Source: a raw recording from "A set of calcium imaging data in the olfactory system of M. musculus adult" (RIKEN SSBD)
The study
In vivo two-photon GCaMP imaging at several levels of the adult mouse olfactory system (sensory neuron cell bodies, their axon terminals in glomeruli, and mitral/tufted cell dendrites and cell bodies), comparing activity during nasal airflow and during odors at several dilutions.

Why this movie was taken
It is one trial of many, with increased nasal airflow as the stimulus; another trial in the record uses amyl acetate. It shows olfactory bulb glomeruli, with signal inferred to come from mitral/tufted cell dendrites. GCaMP (variant not recorded) brightens when calcium rises. Artificial sniffing runs at about one cycle per 0.6 s (inferred). Airflow rates and stimulus times are not recorded; onset at about 43 s is inferred from sampled trials of the series. Both panels show the same 505 x 24 µm strip. Top: fluorescence, gray. Bottom: dF/F against the mean of 36-41 s (black no change, red +30%, yellow +80%, white +150% or more, blue -25%, cyan -50%), with a 4 µm blur. There are 253 frames, 0.111 s apart, each the mean of 3 scans, covering 36.0-63.9 s of a 70 s recording. There is no motion or bleaching correction. The trial was not chosen for what it shows and may be uneventful.

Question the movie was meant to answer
Does calcium signal in these glomeruli change when nasal airflow is increased, and if so where, when and in which direction?

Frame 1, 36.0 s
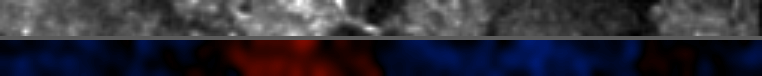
Glomeruli are the olfactory bulb's input units. In each, axons of sensory neurons sharing one odorant receptor excite the apical tufts of mitral and tufted cells, while periglomerular and short-axon cells inhibit those tufts and, in part, the axon terminals. In other work, many sensory neurons also respond to the mechanical force of air, so each sniff can drive the bulb without odor; airflow responses reach about half of glomeruli and differ in size between them (reviewed in PMC13116878). Stronger airflow could therefore raise calcium in some glomeruli and, through inhibition between glomeruli, lower it in others. This trial tests that, with GCaMP reporting calcium, probably in mitral/tufted dendrites.

The strip crosses several patches of bright, finely textured neuropil, probably glomerular tufts, separated by darker gaps that may hold cell bodies or vessels. The inferred airflow step is still about 7 s away, yet the network is not silent. One glomerulus-sized domain, roughly 70-100 µm wide and left of the middle, sits about 8% above its own baseline mean (15% in its brightest part), while much of the neuropil on both sides is about 5% below its mean. Because this frame belongs to the baseline period, the difference reflects ongoing fluctuation, possibly locked to the artificial sniff or spontaneous. One frame cannot separate these, and the weak decreases do not by themselves show inhibition.

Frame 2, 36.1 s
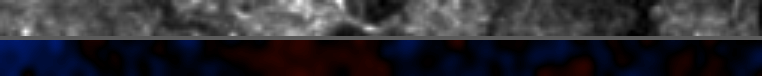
The domain left of the middle that stood above its baseline mean is already settling back. Over about 0.1 s its excess falls from about 8% to 3%, while the neuropil on its other side, toward the right of the strip, rises from about 5% below its mean to near it. The left end stays about 5% low. The strip as a whole therefore becomes more uniform, with no new glomerulus switching on.

A fall this quick could be the tail of a brief calcium transient in the tufts, as calcium is cleared and GCaMP releases it; a sniff-locked input would look like this but should return about every 0.6 s. The indicator's decay is usually slower than this, however, so noise or slight tissue movement, which is uncorrected here, may contribute to the drop. Two frames cannot establish a rhythm, and the airflow step is still ahead, so this describes resting variability only.

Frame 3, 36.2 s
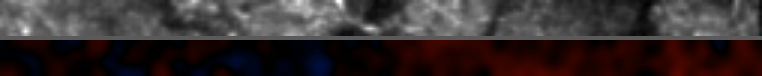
The resting pattern turns over again. The domain left of the middle loses its remaining excess and now lies at or just below its baseline mean, while the left end recovers from its dip to its mean. Most of the neuropil on the other side rises to about 5% above its mean.

That rise spans several glomerular patches and does not stop clearly at the darker gaps between them, so it does not look like one glomerulus being selectively excited. A shared sniff-locked drive, reaching different glomeruli at different phases, could produce such an alternation. A small shift in focus with breathing could too, although the tissue hardly moves sideways. The changes are no larger than the flicker already seen, and less than half a sniff cycle has passed, so neither rhythm nor inhibition can be inferred before the airflow step.

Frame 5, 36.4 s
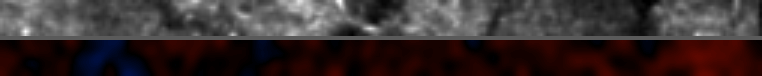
The broad rise in resting calcium signal on the right of the strip crests and begins to ebb. At 36.3 s the neuropil there reaches about 8-11% above its mean, and the left end lifts with it to about 6%. By 36.4 s the glomerular patches just right of the middle have slipped back to about 3%, while the last patch, beyond the wide dark gap, stays highest at about 8%. A small area near the left end dips below its mean again, and the domain left of the middle is back at or just above its own.

A weak input shared by many tufts, outlasted by calcium and GCaMP decay in one glomerulus, could produce this. The gap beside that last patch rises less than the patch does, which slightly favours a neuropil source over a frame-wide brightness change, but focus drift and noise remain possible. If the artificial sniff drives it, the domain left of the middle should brighten again around 36.6 s.

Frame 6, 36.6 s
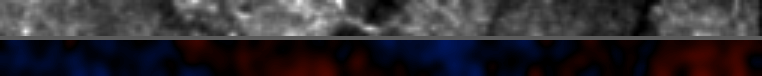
The glomerular domain left of the middle is slightly above its mean when a sniff-locked input would predict, but only weakly. Its calcium signal reaches about 3%, less than the 8% seen one sniff cycle earlier, while the patch just right of the middle falls to about 5% below its mean and the left end to about 3% below. This partly restores the opening pattern and is compatible with a recurring drive to these tufts, though a rise this small could still be flicker. The match is incomplete: the last patch, beyond the wide dark gap, stays about 5% high, whereas most neuropil on that side began slightly low.

Fine texture in the falling patch stays almost in place, so sideways movement is an unlikely cause, but breathing-linked focus change could recur at the same rhythm. The quick fall below the mean need not be inhibition; it could be the trough between inputs, or noise. One return does not prove a rhythm, and a further rise near 37.2 s would strengthen the case.

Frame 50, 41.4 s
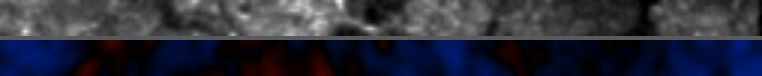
The glomeruli remain in their resting, rhythmic state: nothing resembling an airflow response has appeared by 41.4 s, as expected before the inferred step. The earlier suspicion of a sniff-locked rhythm is now strong. Calcium in the left end and in the patch just right of the middle rises and falls by about 6-8% either way every 0.60 s, cycle after cycle, and no patch has brightened lastingly. In the last cycle both peak near 41.1 s and fall below their means within about 0.3 s. The domain left of the middle follows the same rhythm more weakly but crests nearly half a cycle away, about 0.27 s after the patch just right of the middle. The dim neuropil further right and the last patch run only slightly late, by less than 0.1 s on average.

In other work, sniff-locked cells prefer different phases of the cycle, and tufted and mitral cells differ in theirs (PMC7378796), which would give such staggering without needing mutual inhibition. Breathing-linked focus change could still contribute. The last patch, which averaged about 5% above its mean over the first sniff cycles, has sunk to about 3% below it; slow drift, bleaching or lower tuft activity could explain this.

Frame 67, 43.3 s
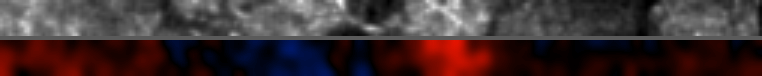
The glomerulus just right of the middle may be starting to respond to stronger airflow. Its calcium signal jumps from about 4% below its mean at 43.2 s to about 18% above it at 43.3 s (nearly 30% in its brightest strands), against a crest of 8% at 42.9 s, and so beyond its resting swing. Oblique strands within it, probably tuft dendrites, brighten in place. The left end rises to about 9%, just past its resting crests, the last patch slightly, while the domain left of the middle is about 4% low.

The same patches rose and fell together at rest, and this rise leaves its trough about 0.6 s after the previous trough, on the resting schedule. Stronger airflow is therefore probably enlarging an existing sniff-locked input, perhaps through mechanosensitive sensory neurons, rather than starting a new rhythm. Timing fits the inferred onset near 43 s, but a single frame cannot exclude a focus shift or show that the response lasts. The dip stays within resting flicker, so it does not show inhibition.

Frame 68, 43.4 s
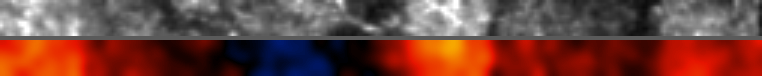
Stronger airflow is now probably exciting several glomeruli at once, each by a different amount. In about 0.1 s, calcium signal in the glomerulus just right of the middle more than doubles, from about 18% to 45% above its mean (about 60% at its brightest). The left end climbs from 9% to about 41%, and the last patch, which had barely risen, reaches about 24%. All three far exceed any resting swing, which strengthens the case for a real response. The neuropil beside the left end and the dim neuropil between the responding patches also rise, to about 15-17%.

The strongest rises fall off sharply at patch borders. That fits tufts receiving separate sensory inputs of different mechanical sensitivity, with the last patch lagging slightly. The tissue moves sideways by well under 1 µm, far too little to create patches of this size.

The domain left of the middle stays about 5% low. It is not sharing the excitation, but a dip that has not deepened does not demonstrate inhibition; its sniff phase simply differs at rest too.

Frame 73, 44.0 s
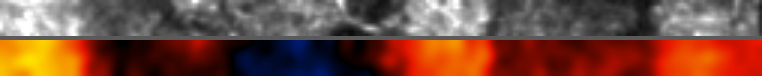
The airflow response is now sustained and rides on the sniff rhythm. Calcium in the glomerulus just right of the middle peaks near 57% at 43.5 s, falls to about 30% by 43.9 s, then climbs to about 45% at 44.0 s. This second rise comes roughly 0.6 s after the first, as repeated sniff-locked input predicts. The left end peaks slightly later, near 70%, and drops only to about 56% before rising again; the last patch peaks at about 42% at 43.6 s and also stays elevated. Slower decay or longer-lasting input to those tufts could explain their shallower troughs.

Persistence with stable tuft texture makes a brief focus shift an unlikely cause, though a lasting one is not excluded. Not all neuropil stays excited: the region beside the left end joins only the first wave, reaching about 17% before falling to about 4% by 43.9 s.

The domain left of the middle stays about 1-8% low, least as its neighbours ebb and most as they rise. This opposite phase fits inhibition between glomeruli, but also the alternation already present at rest.

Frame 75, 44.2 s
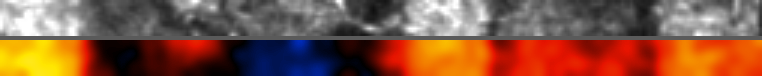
The second sniff-locked wave after the airflow step again recruits the dim neuropil between the glomerulus just right of the middle and the last patch, a little more strongly than the first. Its calcium signal climbs from about 15% to 28% above its mean, against a first crest of 24%. The glomerulus peaks near 60% at 44.1 s and has begun to ebb by 44.2 s, while the dim neuropil and the last patch (now about 48%) are still gaining. Both also ran slightly late at rest, so airflow is probably amplifying an existing sniff-phase order. Weaker or slower sensory input could explain the lag. Out-of-focus light from active neighbours may add to it, since the dark gap before the last patch also rises.

The left end crests near 75-80%, yet the neuropil beside it stays near baseline, so excitation remains selective. The domain left of the middle again sinks, to about 8% below its mean. Its crests between these dips now stop at or just below its mean, instead of about 3% above it as at rest. Repeated dips opposite its neighbours' rises are compatible with inhibition, but phase-shifted input or breathing-linked focus change could still explain them.

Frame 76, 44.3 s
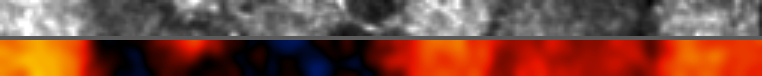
The sniff-locked wave is now ebbing across the excited glomeruli, probably because sensory input pauses between sniffs while calcium is cleared from the tufts. The glomerulus just right of the middle falls from about 55% to 40% above its mean, the left end from about 74% to 60%, and the last patch turns down to about 42%. The dim neuropil between them also turns down, from 28% to about 22%. None returns to baseline, so successive inputs still sum into a raised calcium level.

The domain left of the middle recovers from about 8% low to near its mean, so most of each dip comes and goes within a sniff. Yet its average over each whole sniff since the step is about 3-4% below its resting level, beyond its resting cycle-to-cycle spread, so a shallow lowering probably underlies the oscillation. Inhibition, reduced sensory input or a small focus change could each produce that. Between this domain and the left end, a small spot holds near 30%, perhaps a separate group of tufts.

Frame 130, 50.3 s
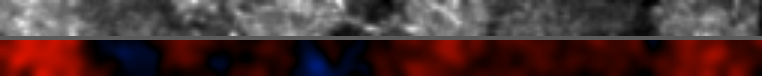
Sniff-locked excitation continues in the same glomeruli, but the raised calcium level beneath it has mostly gone. The glomerulus just right of the middle falls to about its mean at 49.8 s and crests near 23% at 50.1 s, against swings of about 30% to 60% early in the response. The left end now crests near 28% instead of 75-80%, the last patch near 18% instead of about 48%, and the dim neuropil near 15%. The dim neuropil declines less smoothly: it surged again at about 46 s, cresting near 27% while its neighbours were already fading.

Each input thus still moves calcium, but the tufts now largely recover between sniffs. Sensory adaptation, presynaptic inhibition of the axon terminals or weakened airflow could explain this; without stimulus times they cannot be separated, and bleaching or focus drift may contribute.

The domain left of the middle still dips to about 6% low as its neighbours crest, and it averages about 2-3% below its mean over each sniff. Because its dip has shrunk much less than their excitation, inhibition simply proportional to their activity looks unlikely to explain its rhythm; phase-shifted input or baseline drift fits better.

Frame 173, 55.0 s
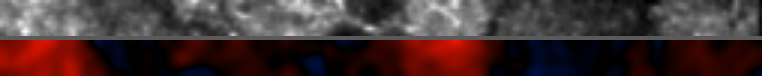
Sniff-locked excitation has narrowed to two glomeruli. In the one just right of the middle, calcium swings from about 5% above its mean at 54.6 s to 27% at 54.9 s, no smaller than at 50 s and still beyond its resting swing. The left end cycles from about 5% to 24%. The last patch, which crested at about 18%, now reaches only about 5% after a trough 5% below its mean, and the dim neuropil stays at or below its own.

Weaker airflow alone should have reduced all of these. Uneven decline instead suggests stronger adaptation or inhibition in some glomeruli, or different airflow thresholds. The last patch was already sinking at rest, however, so local focus drift or bleaching may explain part of its loss.

The domain left of the middle is raised by about 6% in its neighbours' trough and returns to its mean as they rise, keeping its opposite phase. Its average over each sniff has climbed back to about its resting level, so the shallow lowering seen earlier has ended while two neighbours are still strongly driven.

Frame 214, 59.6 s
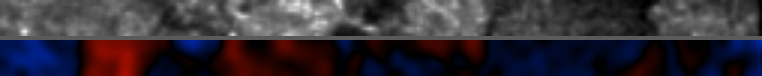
The airflow response ends between about 55.2 and 55.8 s, and calcium then rises in glomeruli that were not excited. Averaged over a sniff, the left end falls from about 14% above its mean at 54.9 s to 5% below it at 56.1 s, and the glomerulus just right of the middle from 15% above to 5% below. Both undershoot, to about 7-8% low near 56.7 s. The glomerulus just right of the middle is back near its mean by about 59 s, and now swings only as at rest; the left end is still about 6% low.

The neuropil beside the left end, near baseline since the first wave of the response, starts to rise at about 55.9 s, reaches about 20% by 57.2 s and holds about 16% at 59.6 s with little sniff modulation and a fairly sharp border. The domain left of the middle rises with it, averaging about 10% above its mean near 57 s and about 6% at 59.6 s, its sniff rhythm continuing on top. This looks like an off response, known for odors in juxtaglomerular neurons (PMC3578271). Release from inhibition or rebound after it could cause it. The stimulus offset is not recorded, but in the amyl acetate trial of this same strip these two patches also rise, and the left end also undershoots, as its response ends near 55.3 s. Spontaneous activity or random focus drift is therefore an unlikely cause.

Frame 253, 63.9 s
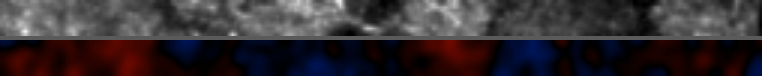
The network keeps its resting sniff rhythm, with no renewed airflow response, while the late elevations slowly decay. Calcium in the glomerulus just right of the middle falls from about 7% above its mean at 63.3 s to 10% below at 63.7 s, then returns to 6% by 63.9 s, one sniff cycle later. The left end and last patch follow with similar or smaller swings. The left end's average recovers to its mean by about 62 s, which makes bleaching an unlikely cause of its earlier low.

The domain left of the middle again opposes them, peaking near 7% at 63.6 s and dipping slightly by 63.9 s. Its alternation has much the same phase before, during and after strong excitation of its neighbours, which favours phase-shifted input or breathing-linked focus change over airflow-driven inhibition as the source of the rhythm. Its late elevation is a separate, slower change, now down to about 3-4% on average.

The patch beside the left end has sunk from about 16% to 9%, so its elevation has lasted some 8 s and is fading. Overall, airflow probably evoked selective, sniff-locked excitation that faded unevenly, with a shallow lowering in the domain left of the middle, and its end was followed by slow calcium rises in patches that were not persistently excited.

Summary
In each glomerulus, sensory axons excite mitral and tufted cell tufts, while local interneurons restrain both. GCaMP here probably reports the tufts' calcium. From 36 to 43 s these glomeruli were already weakly rhythmic at 0.60 s, matching artificial sniffing, and the domain left of the middle crested about 0.27 s after its neighbours. At 43.3-43.4 s, probably as airflow rose, calcium climbed in the glomerulus just right of the middle, the left end and the last patch, without a change in sniff phase. Early crests, at 43.5-44.2 s, averaged about 60%, 78% and 48% above the mean. The surge declined over about 3 s to a smaller response that rose and fell with each sniff, fairly steady until about 55 s in the first two; the last patch had faded by 55.0 s. The response ended at about 55.2-55.8 s. The left end and the glomerulus just right of the middle then undershot, while the patch beside the left end and the domain left of the middle rose slowly. Both elevations were fading at 63.9 s, and the weak alternation persisted.

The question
The movie largely answers it. Calcium signal rises selectively, starting at 43.3 s, in three glomerular patches, with weaker rises in the dim neuropil and a brief one beside the left end. The rise is largest at 44.1-44.2 s and smaller by 50.3 s. It starts and ends sharply about 12 s apart, as a stimulus step would produce. Neither stimulus time is recorded, but in the amyl acetate trial of the same strip a response ends within about 0.3 s of the same time. A decrease during airflow is small: the domain left of the middle averages about 4% below its mean from 43.5 to 47 s (6% in the half nearer the glomerulus just right of the middle), beyond its resting cycle-to-cycle spread of 1-2%, and recovers before 55 s. By comparison, the glomerulus just right of the middle is held about 15% low during the amyl acetate response. After the response the direction reverses: excited patches fall below their means and two others rise. This is one uncorrected trial; sideways movement was under 1 µm, but focus change and repeatability across airflow trials remain open.

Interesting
1. The left end undershoots by about 5-8% for about 6 s after its response, then recovers; the glomerulus just right of the middle does so for about 3 s. That could be post-excitation inhibition, reduced sensory release or calcium clearance below the resting level. The dip is clear, bleaching is unlikely, and the left end undershoots more deeply after amyl acetate, but its cause is uncertain. Repeated trials with a calcium-insensitive reference dye and block of GABA receptors would test this.

2. Glomeruli adapt differently: the last patch fades by 55.0 s while two others still follow each sniff. Receptor-specific mechanical sensitivity or presynaptic inhibition could explain this; in other work, diverse adaptation to odor is already present in the glutamate input to mitral and tufted cells (PMC8059884). I am moderately sure of the difference, less of the cause, because the last patch was drifting at rest. Imaging sensory terminals and tufts together at several airflow rates would separate these.

3. The patch beside the left end joins only the first wave of the response, then rises from 55.9 s to about 20% near 57.2 s and is still about 9% high at 63.9 s; the domain left of the middle, slightly lowered during airflow, rises with it to about 10%. This looks like an off response, perhaps release from inhibition or rebound. I am fairly confident that it follows the offset, because the same two patches rise at the end of the amyl acetate response, but not of the mechanism. Varying airflow duration would show whether the rise moves with the offset.

